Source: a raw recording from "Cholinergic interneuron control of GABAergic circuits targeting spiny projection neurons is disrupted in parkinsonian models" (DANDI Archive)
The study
The authors ask how striatal cholinergic interneurons, which release acetylcholine, influence GABAergic circuits onto spiny projection neurons, and compare healthy mice with Parkinson's disease models.

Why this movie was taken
It is one of many repeated trials imaging acetylcholine in fields of control and model slices; it was not chosen for what it shows and may be uneventful. This is a control male C57BL/6 mouse (mouse 3 of its group, slice 2, field 3, trial 1). Striatum in a live 280 µm sagittal slice is imaged by two-photon (920 nm) with GRAB-ACh3.0, a membrane sensor that brightens on binding extracellular acetylcholine. Left: fluorescence, fixed contrast. Right: dF/F against the 3 s before the pulse, -20% (black) to +150% (white). The field is a disc 50 µm across; black corners and central dot are unscanned; fine flicker is photon noise. There are 195 frames, about 51 ms apart, 0 to 9.967 s. One electrical pulse is logged at 4.95 s, from a bipolar electrode outside the field. Three-frame smoothing blurs timing slightly; spatial smoothing, stronger on the right, limits fine detail. Motion and bleaching are uncorrected. The view may be rotated or mirrored. No structures are labelled.

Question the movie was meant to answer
Does sensor fluorescence in this field change around a single pulse and, if so, when, where and for how long?

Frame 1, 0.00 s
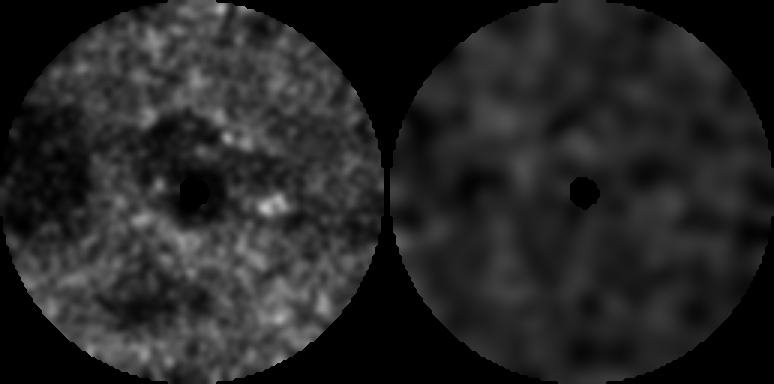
The tissue is striatal neuropil, a dense felt of spiny projection neuron dendrites, axons and glial processes, threaded by the branching axons of cholinergic interneurons. These interneurons make up only a few percent of striatal neurons, but they supply most of the local acetylcholine. Many fire spontaneously in slices, and acetylcholinesterase quickly breaks down what they release. Acetylcholine acts on muscarinic receptors and on nicotinic receptors, including those on some GABAergic interneurons, which is how it can reach projection neurons through GABA circuits.

GRAB-ACh3.0, built on a muscarinic receptor, sits in cell membranes and reports acetylcholine outside them. Here it lights a mottled neuropil around several dark gaps. Those roughly 10 µm or more across are probably cell bodies, whose interiors lack membrane sensor, though vessels or fibre bundles could look similar. The small bright spot near the centre may be sensor-rich membrane or autofluorescent material.

The slice is at rest, nearly five seconds before the pulse. dF/F is near zero, with only weak patches that noise could explain, so no release event stands out. Resting brightness mixes sensor expression with any tonic acetylcholine, so it cannot give the ambient level. The pulse will test whether nearby cholinergic axons can be driven to release, and how quickly the signal clears.

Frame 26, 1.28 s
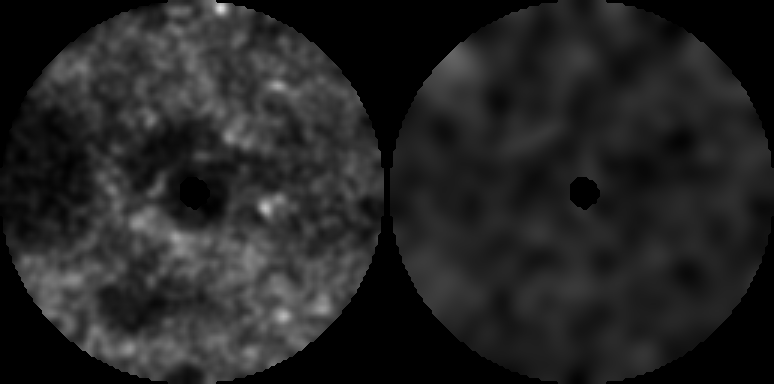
The slice stays at rest, with no acetylcholine rise shared across the field. The strongest local changes are all at the field's rim: a patch of about 40-50% near 0.7 s, another of about 40% near 1.1 s, and a third that begins near 1.05 s and is still about 40% above baseline at 1.28 s. The first two fade within about 0.2 s. The third is larger and longer than the flicker elsewhere, so photon noise alone is a poor explanation. It could be local release from a cholinergic axon just outside the scan, but slightly unstable sampling at the rim could look the same.

Quiet neuropil does not mean silent axons. In other slice work these interneurons fire spontaneously at about 2-10 spikes per second (PMC6587740). If they do so here, their unsynchronised release would probably merge into a steady background that dF/F subtracts.

Average dF/F sits about 4% above the later reference period, and raw fluorescence is slowly falling. Gradual bleaching is the simplest explanation, although a small fall in ambient acetylcholine cannot be excluded. The dark gaps and the bright spot hold their places, which fits fixed tissue structure and suggests that the spot is not a passing release event.

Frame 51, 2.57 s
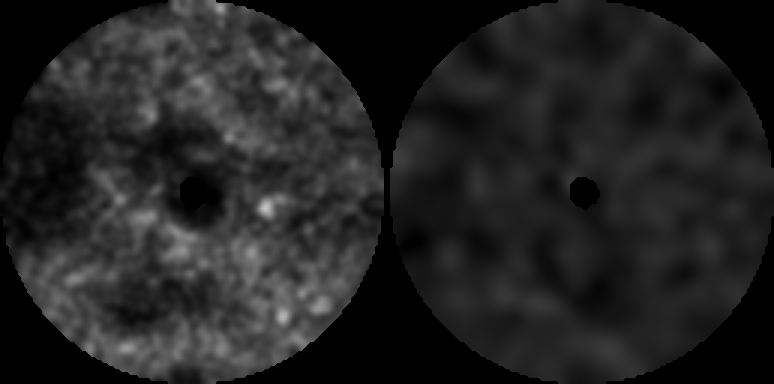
The neuropil is still at rest, with no field-wide acetylcholine transient. The rim patch seen at 1.28 s persists, weakening unevenly, until about 1.5 s, so it lasts about half a second in all. That is long enough to resemble a local release event blurred by the sensor, but the patch is cut off by the edge of the scan, where sampling is least secure, so its cause stays open. Away from the rim, weak dF/F patches keep changing place within about 0.2 s, and photon noise remains the simplest explanation for them.

The field shows no shared brightening of the kind expected if many cholinergic axons released together without a stimulus. Scattered single-axon release could still go undetected beneath the noise and smoothing.

From about 1.95 s the recording is inside the reference period, so an average dF/F near zero is now partly built in. Raw fluorescence has slipped by about 3% since the first second, which bleaching would explain, and the dark gaps stay put. Nothing suggests a sudden change in ambient acetylcholine or tissue position.

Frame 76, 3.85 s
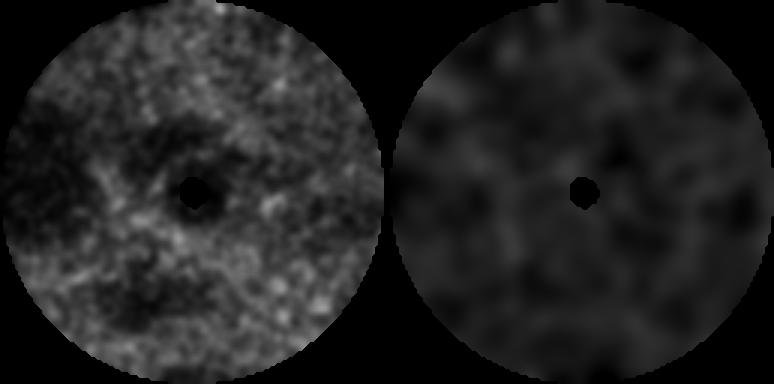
The striatal neuropil remains at rest about a second before the pulse, with no acetylcholine transient above the noise. The faint dF/F patches near the dark gaps do not stay in one place from one view to the next, about 0.2 s apart, so none behaves like a sustained release event.

The lack of a shared rise is plausible for a slice. In the intact brain, thalamic and cortical inputs help cholinergic interneurons fire together, and slicing cuts many of these inputs from their cell bodies. Any interneurons still firing here are probably doing so out of step, but their spikes are not visible.

The small bright spot looks dimmer now, but it has dimmed and recovered within this interval without a matching dF/F event. Photon noise or a slight focus shift explains this better than local acetylcholine. The other structures hold their places, leaving a stable baseline for judging the pulse.

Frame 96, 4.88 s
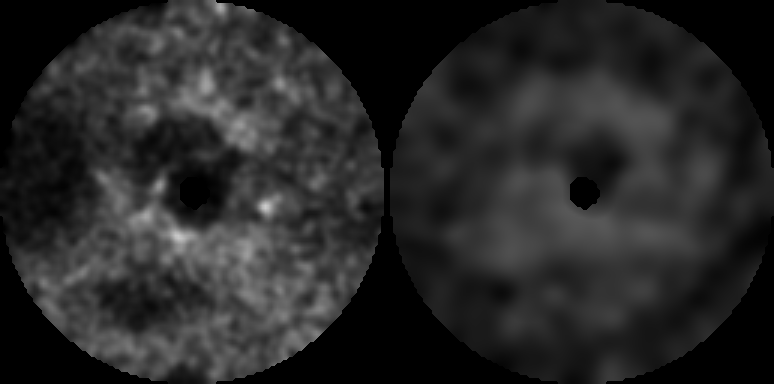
The neuropil has begun its first acetylcholine rise of the trial. After staying flat through 4.73 s, GRAB-ACh3.0 brightens by roughly 20 to 30% over a broad central area at 4.88 s, and raw fluorescence also strengthens around the central dark gap. The breadth and suddenness suggest that many cholinergic axons released together, unlike the scattered flicker before. The pulse probably excited these axons directly, with possible help from glutamatergic fibres driving the interneurons.

The apparent lead over the 4.95 s pulse need not mean spontaneous release, because three-frame smoothing can bring the next frame's response into this one. The spared rim is probably not a release boundary either: if the disc is scanned in a spiral from the rim inward, only the centre of that next frame would be sampled after the pulse.

The dark gap beside the centre responds little, as expected if it is a cell body whose interior lacks membrane sensor.

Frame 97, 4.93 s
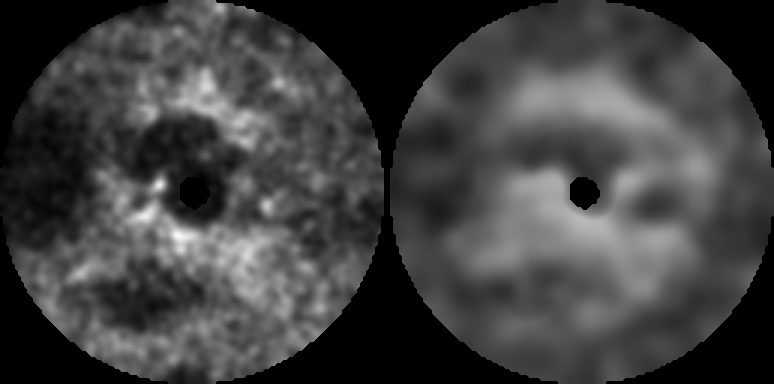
The neuropil is now in the steep rise of its evoked acetylcholine response. Around the central gap, GRAB-ACh3.0 climbs within about 50 ms from roughly 25% to about 70% above baseline, and to about 90% in the brightest parts, while raw fluorescence strengthens in the same places. A near-synchronous volley in many cholinergic axons would do this, probably with release outpacing acetylcholinesterase for now and sensor binding adding some lag. The label still precedes the pulse, but smoothing mixes in later samples.

The rim has also begun to brighten, to roughly 15-30%. Spiral scan order fits this later, smaller rise, so it need not show acetylcholine spreading outward from the centre.

The tissue also moves as the response begins: its fixed structures shift together by about 0.2 µm. That is far too little to brighten the whole neuropil, but it can exaggerate or hide dF/F at the edges of gaps and bright points.

The crescent-shaped gap by the centre stays weak, which fits a sensor-poor cell interior. The small bright spot sits in a weak patch too, and its raw signal does not rise with the surrounding neuropil. Autofluorescence, or sensor trapped inside a cell, now seems likelier than the responsive sensor-rich membrane I first offered.

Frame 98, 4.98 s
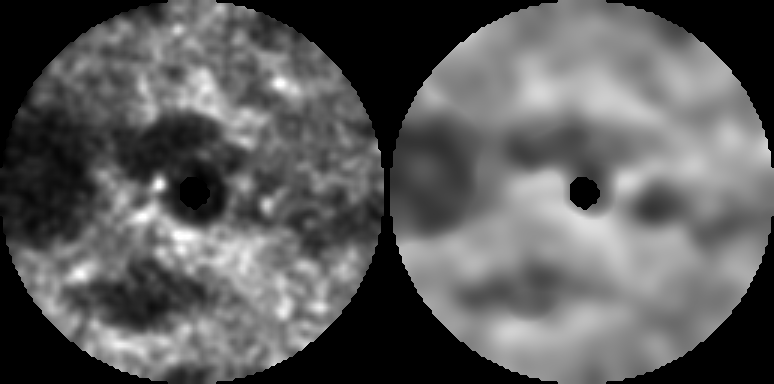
The evoked acetylcholine rise now fills the neuropil across the whole field. GRAB-ACh3.0 climbs from about 20-40% to roughly 70-100% above baseline near the rim, and to about 110-125% in the brightest neuropil around the centre. The rim's catch-up supports the scan-order explanation. It also fits release from cholinergic axons throughout this tissue better than spread from a central source, since acetylcholinesterase probably limits diffusion over such distances. The central gain is smaller than in the previous step, so the sensor may be nearing its peak, though smoothing still mixes in some pre-pulse signal.

With the neuropil lit, the sites that respond poorly stand out: the large gap at the edge, the crescent, the lower gap and the patch holding the small bright spot. All stay near 20-50%, as expected of sensor-poor interiors receiving some blurred signal from neighbouring membrane. The bright spot's weak response again favours autofluorescence or trapped sensor.

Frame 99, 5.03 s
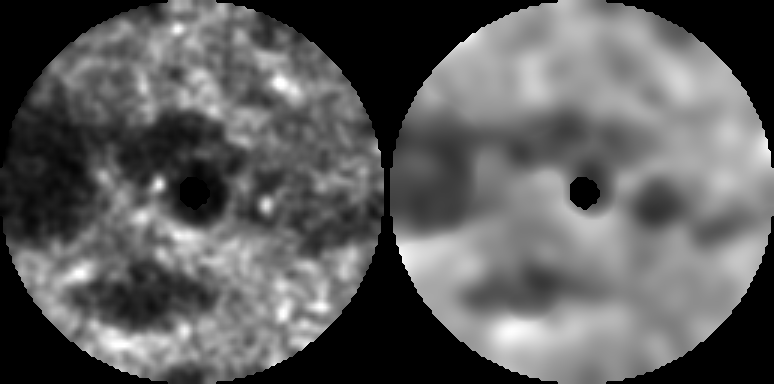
The evoked acetylcholine response is probably reaching its peak. GRAB-ACh3.0 has stopped climbing around the centre, easing from about 110-125% to 95-110% above baseline in its brightest parts, while parts of the rim and the neuropil beyond the lower gap still rise to roughly 130-145%. The central drop is small enough to need later confirmation, but a later peak at the rim again fits inward scanning and smoothing better than spreading acetylcholine.

A plateau so soon after the pulse suggests a brief volley from cholinergic axons rather than continuing release. Acetylcholinesterase is probably already removing free transmitter, while sensor still holding acetylcholine keeps the signal high.

The strongest patches could reflect denser release sites, but part of their height comes from the tissue, now shifted by about 0.25 µm, which carries brighter neuropil over dim gap edges. Allowing for that shift, the strip beyond the lower gap reaches about 110% rather than 130%. The large edge gap, the crescent, the lower gap and the bright-spot patch remain weak, so these differences appear to be fixed tissue structure rather than delayed responses.

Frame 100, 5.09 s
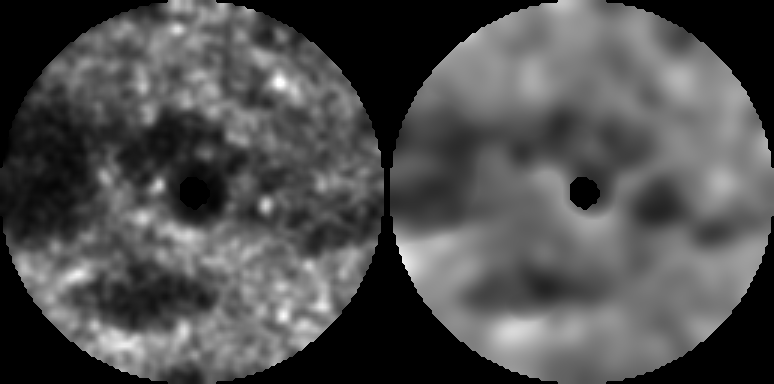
Acetylcholine clearance now appears to outpace release throughout the neuropil. GRAB-ACh3.0 falls from roughly 70-95% to about 50-75% above baseline in much of the field, and raw fluorescence dims too. The rim patches that were still rising have also turned down, so the central drop in the last note was probably the start of a real decline.

The volley from cholinergic axons was therefore probably brief, with acetylcholinesterase removing free transmitter while sensor molecules gradually let go of theirs. Free acetylcholine has probably fallen further than the signal shows, because the sensor's unbinding lags behind it. One step is too short to give a decay time.

Centre and rim decline together, with no brighter front moving outward, which again argues against spread from a single source. The stronger patches beyond the lower gap and near the rim remain brighter than their surroundings, while the bright-spot patch falls close to baseline. Much of this pattern therefore reflects stable local differences in sensor response or release, sharpened at the gap edges by the small tissue shift.

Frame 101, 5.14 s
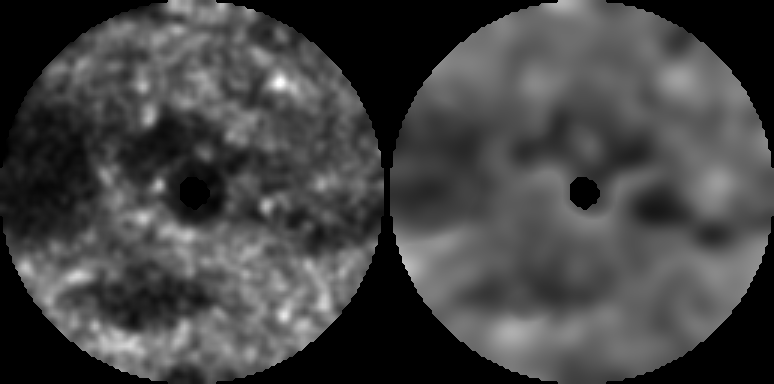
Acetylcholine clearance continues across the whole neuropil. GRAB-ACh3.0 drops in one step from roughly 50-75% to about 40-55% above baseline in most of the field, so around 100 ms after its field-wide peak the signal has lost a little under half its height. That fits a single brief volley from cholinergic axons, with acetylcholinesterase removing the transmitter and little renewed release to sustain it.

Tissue movement cannot explain the fall. The structures remain displaced by about 0.25 µm, with hardly any change since the peak, while the neuropil dims on every side; allowing for the shift leaves the average response almost unchanged. The shift still colours fine detail: the stronger patches near the rim and beyond the lower gap stand at about 70-85%, but the strip beyond the gap loses some of that excess once it is allowed for. The rim point keeps its excess, consistent with a local difference in response, although a change of focus is not excluded. The bright-spot patch is now near baseline, although the spot remains visible, which further favours autofluorescence or trapped sensor.

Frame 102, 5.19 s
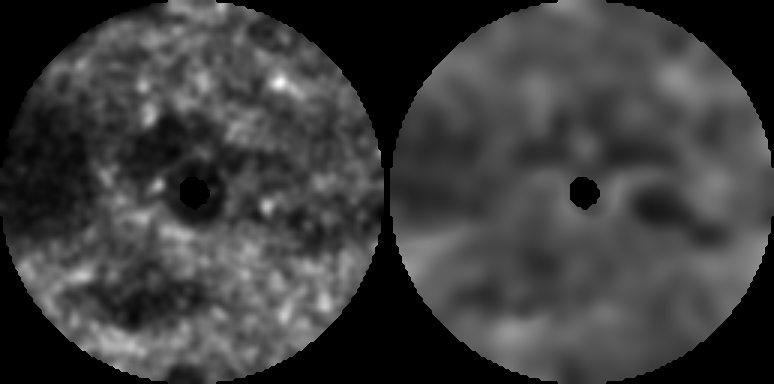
The neuropil is still clearing acetylcholine, now in smaller steps. GRAB-ACh3.0 falls from about 40-55% to roughly 30-40% above baseline in most of the field, a loss of about 10 points compared with about 15 in the step before. Each step since the peak removes roughly a quarter of what remains, suggesting a near-exponential early decay with a time constant near 0.2 s, though noise and smoothing make this provisional. Such a decay would fit breakdown by acetylcholinesterase together with sensor unbinding. In other slices, inhibiting the enzyme lengthened GRAB-ACh3.0 transients (PMC13449880), but this signal alone cannot say which is slower here.

No second rise interrupts the fall, so the cholinergic axons show no sign of a delayed, shared volley. Muscarinic autoreceptors may be restraining further release, but that is not tested here.

A bright point in the neuropil near the rim still carries a strong response, about 65%, unlike the spot near the centre, whose patch stays close to baseline. The rim point is therefore probably responsive, sensor-rich membrane, possibly close to release sites.

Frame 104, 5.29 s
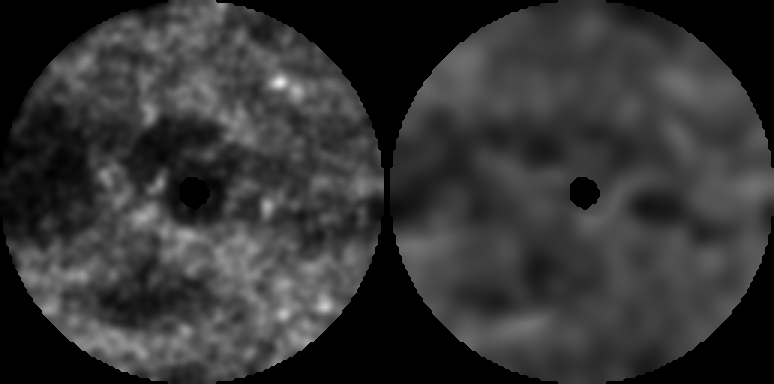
Acetylcholine clearance continues, but the decline is slowing. GRAB-ACh3.0 falls from about 30-40% to roughly 20-30% above baseline in most of the neuropil over 100 ms, with an intermediate level halfway through. Each step now removes a little under a fifth of what remains, against a quarter just after the peak, so the time constant near 0.2 s is too short for the tail, although noise weighs more at these low levels.

A slower tail could come from sensor molecules still releasing bound acetylcholine, or from a little transmitter lingering or being released late. The smooth fall across the field gives no sign of a second synchronous volley from the cholinergic axons.

The responsive point near the rim and the strip beyond the lower gap both fall to about 40-45%, so the regional differences shrink in size as the response fades. The bright-spot patch is already at or slightly below baseline, a dip that noise could explain.

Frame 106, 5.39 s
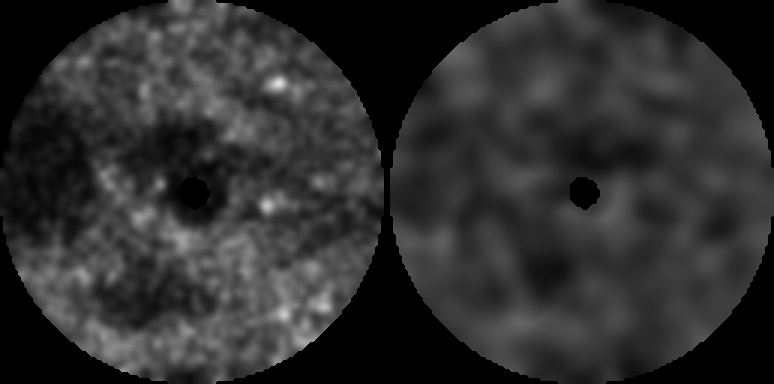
Acetylcholine clearance is reaching its late phase, about 0.45 s after the pulse. GRAB-ACh3.0 eases from about 20-30% to roughly 10-20% above baseline in most of the neuropil, passing through intermediate levels, so the remaining signal is close to the noise. The fall since about 5.2 s has been slower than the first, with a time constant nearer 0.3 s. Most transmitter from the volley has probably been broken down by acetylcholinesterase, leaving mainly sensor unbinding and perhaps a little residual acetylcholine.

The regional pattern is fading but not gone. The strip beyond the lower gap falls to about 35% and the responsive point near the rim to about 30%, both still above their surroundings, while a weak patch near the central gap sits around baseline. The slight tissue shift, which persists, probably adds to the strip's excess. The bright-spot patch has edged back up to slightly above baseline, so its earlier dip was probably noise. Nothing suggests renewed shared release from the cholinergic axons.

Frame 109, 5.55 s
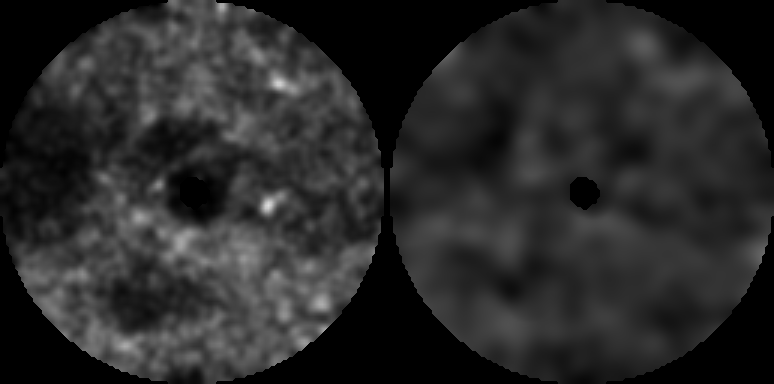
Acetylcholine clearance is nearly complete about 0.6 s after the pulse. GRAB-ACh3.0 eases from roughly 10-20% to about 5-15% above baseline across most of the neuropil, a small loss over 150 ms compared with the early fall. The remainder is probably sensor still unbinding, perhaps with a trace of residual acetylcholine, but noise hides the exact end of the tail.

Two places keep a longer tail. The strip beyond the lower gap and the responsive point near the rim still stand near 25-30%, while weak patches elsewhere shift or fade from view to view. Acetylcholine may clear more slowly there, or the sensor may be denser. However, the tissue is still displaced by about 0.2 µm and may have moved slightly in focus too, which could keep small bright structures raised without any acetylcholine.

For nearby cells, this means a brief acetylcholine pulse, although muscarinic signalling inside them could outlast it. In other work, cholinergic interneurons often pause after synchronous activation, which might lower ambient acetylcholine. No field-wide dip below baseline appears yet, and uncorrected bleaching could mimic one later.

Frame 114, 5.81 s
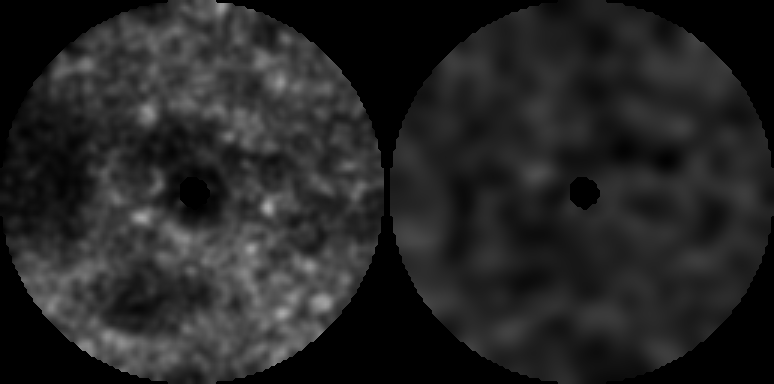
The neuropil is back near its resting acetylcholine signal about 0.85 s after the pulse. GRAB-ACh3.0 eases from roughly 5-15% to about 0-10% above baseline across most of the field, a change now comparable to the noise. The volley's transmitter has probably been cleared almost completely, with any remainder reflecting late sensor unbinding or a trace of acetylcholine.

A faint patch between the crescent and the central gap recurs at about 15-25%, but it changes shape and position between views. Low resting fluorescence there inflates noise in dF/F, and smoothing links neighbouring views, so it is weak evidence for local release.

The cholinergic axons show no second shared release. Nor does the field fall clearly below baseline, so a pause in interneuron firing, if one occurs, has not lowered ambient acetylcholine enough to detect here. A slowly dimming sensor tail could also hide a small dip.

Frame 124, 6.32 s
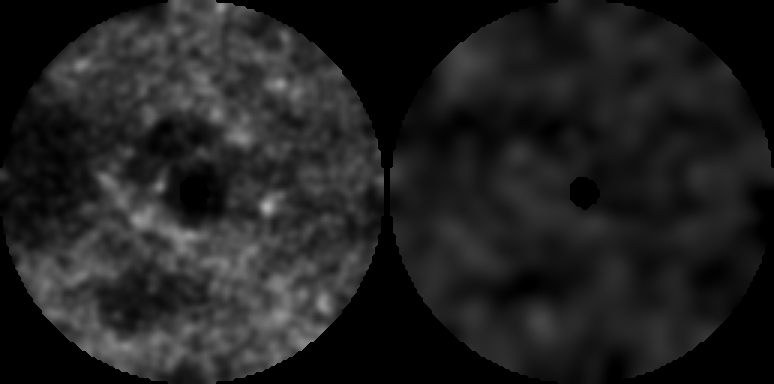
The neuropil is now at rest, about 1.4 s after the pulse, and its acetylcholine signal shows no clear further change. GRAB-ACh3.0 settles to within a few percent of baseline on average, with weak patches on either side of that level. Nearly all the measurable response therefore fell within the first second, as expected if acetylcholinesterase cleared a single volley and the sensor then unbound.

The faint patch beside the central gap spreads along the gap's edge at 5.91-5.96 s but has mostly faded by 6.06 s, and other patches appear elsewhere at similar strength. This strengthens the case for noise over local release from a cholinergic axon.

Ambient acetylcholine neither rebounds nor falls clearly below its pre-pulse level. The interneurons could have paused and resumed firing unseen, because tonic release may be too small to detect here. The tissue is still displaced by roughly 0.15 µm and easing back although the signal has already returned, so the acetylcholine transient and the movement follow different time courses.

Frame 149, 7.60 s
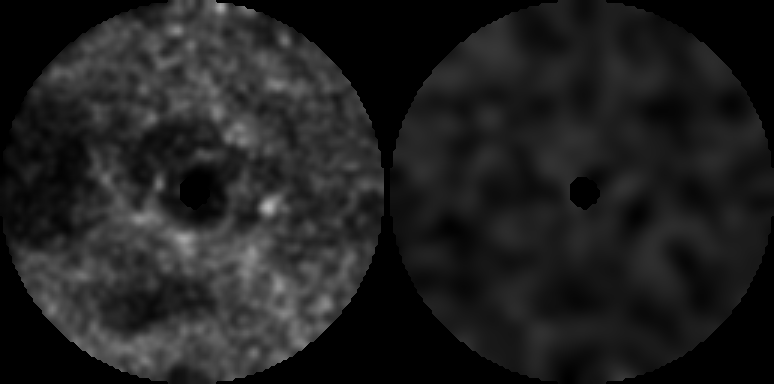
The neuropil stays at its resting acetylcholine level from 1.4 to about 2.65 s after the pulse, with GRAB-ACh3.0 averaging about 1-2% below its level just before the pulse. Most weak patches come and go between views, including beside the central gap. One at the rim, at the place that brightened near 1.3 s, holds near 20% until about 6.5 s. It could be a recurring release site just outside the scan, but unstable sampling at the edge is at least as likely.

The sensor's tail should have gone by now, so it can no longer hide a sizeable dip as it could earlier. None appears: the slight shortfall fits the slow dimming already under way before the pulse, which is probably bleaching. The cholinergic interneurons therefore show no lasting loss of tonic release large enough to detect. A short pause could already have ended, and GRAB-ACh3.0 may respond too weakly to low ambient acetylcholine to report a small drop.

The tissue also drifts back towards its original position over this second, without a matching change in field brightness. The pulse therefore left no detectable lasting change in extracellular acetylcholine, although this says nothing about slower muscarinic effects inside nearby cells.

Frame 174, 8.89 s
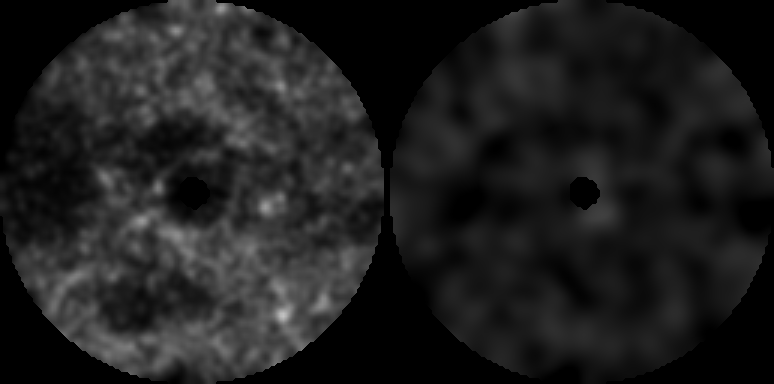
The neuropil remains at its resting acetylcholine level until about 3.95 s after the pulse, with GRAB-ACh3.0 averaging near its pre-pulse value and no release event above the noise. Small patches of about 10-25% appear around the central gap at 8.22, 8.68 and 8.89 s, but on different sides, with a weak dip beside it at 8.48 s. Noise is inflated in this sensor-poor area, so these patches are not good evidence for release from a nearby axon.

The synchronous volley therefore did not set off detectable later bursts among the cholinergic axons. In other work, cholinergic interneurons can inhibit one another indirectly, by exciting GABAergic interneurons through nicotinic receptors, and their muscarinic autoreceptors restrain release. Either could help keep the response to one volley, but the quiet field could equally mean that nothing drove the axons together again. Unsynchronised tonic firing could continue unseen.

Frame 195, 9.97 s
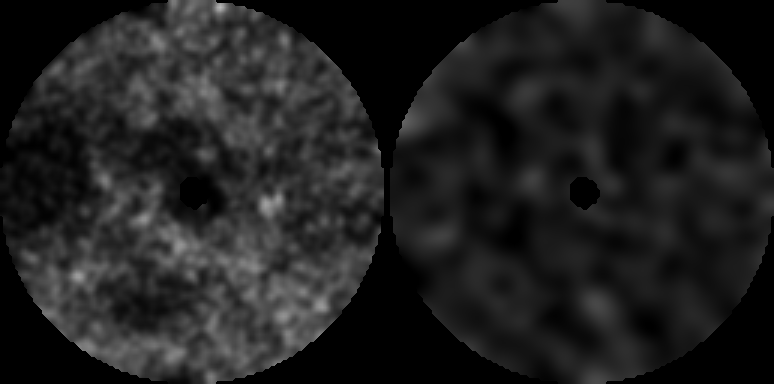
The neuropil ends the trial at its resting acetylcholine level, about 5 s after the pulse, with no release event above the noise. GRAB-ACh3.0 averages within about 2% of its level just before the pulse, a difference that slow bleaching would explain. A patch beside the central gap at 9.76 s has gone by 9.97 s, when others of roughly 20-30% appear at the rim and elsewhere. The last view may be noisier because smoothing has no later frame to draw on, so these are not good evidence for axonal release.

Across the trial, the pulse evoked one field-wide acetylcholine transient, which peaked within about 100 ms, fell to half about 0.2 s after the pulse and had nearly gone by 0.85 s. That fits a brief volley from many cholinergic axons, ended by acetylcholinesterase and sensor unbinding. Without receptor or enzyme blockers, this trial cannot show how the axons were recruited or what limited further release, nor whether the acetylcholine changed GABA input to projection neurons.

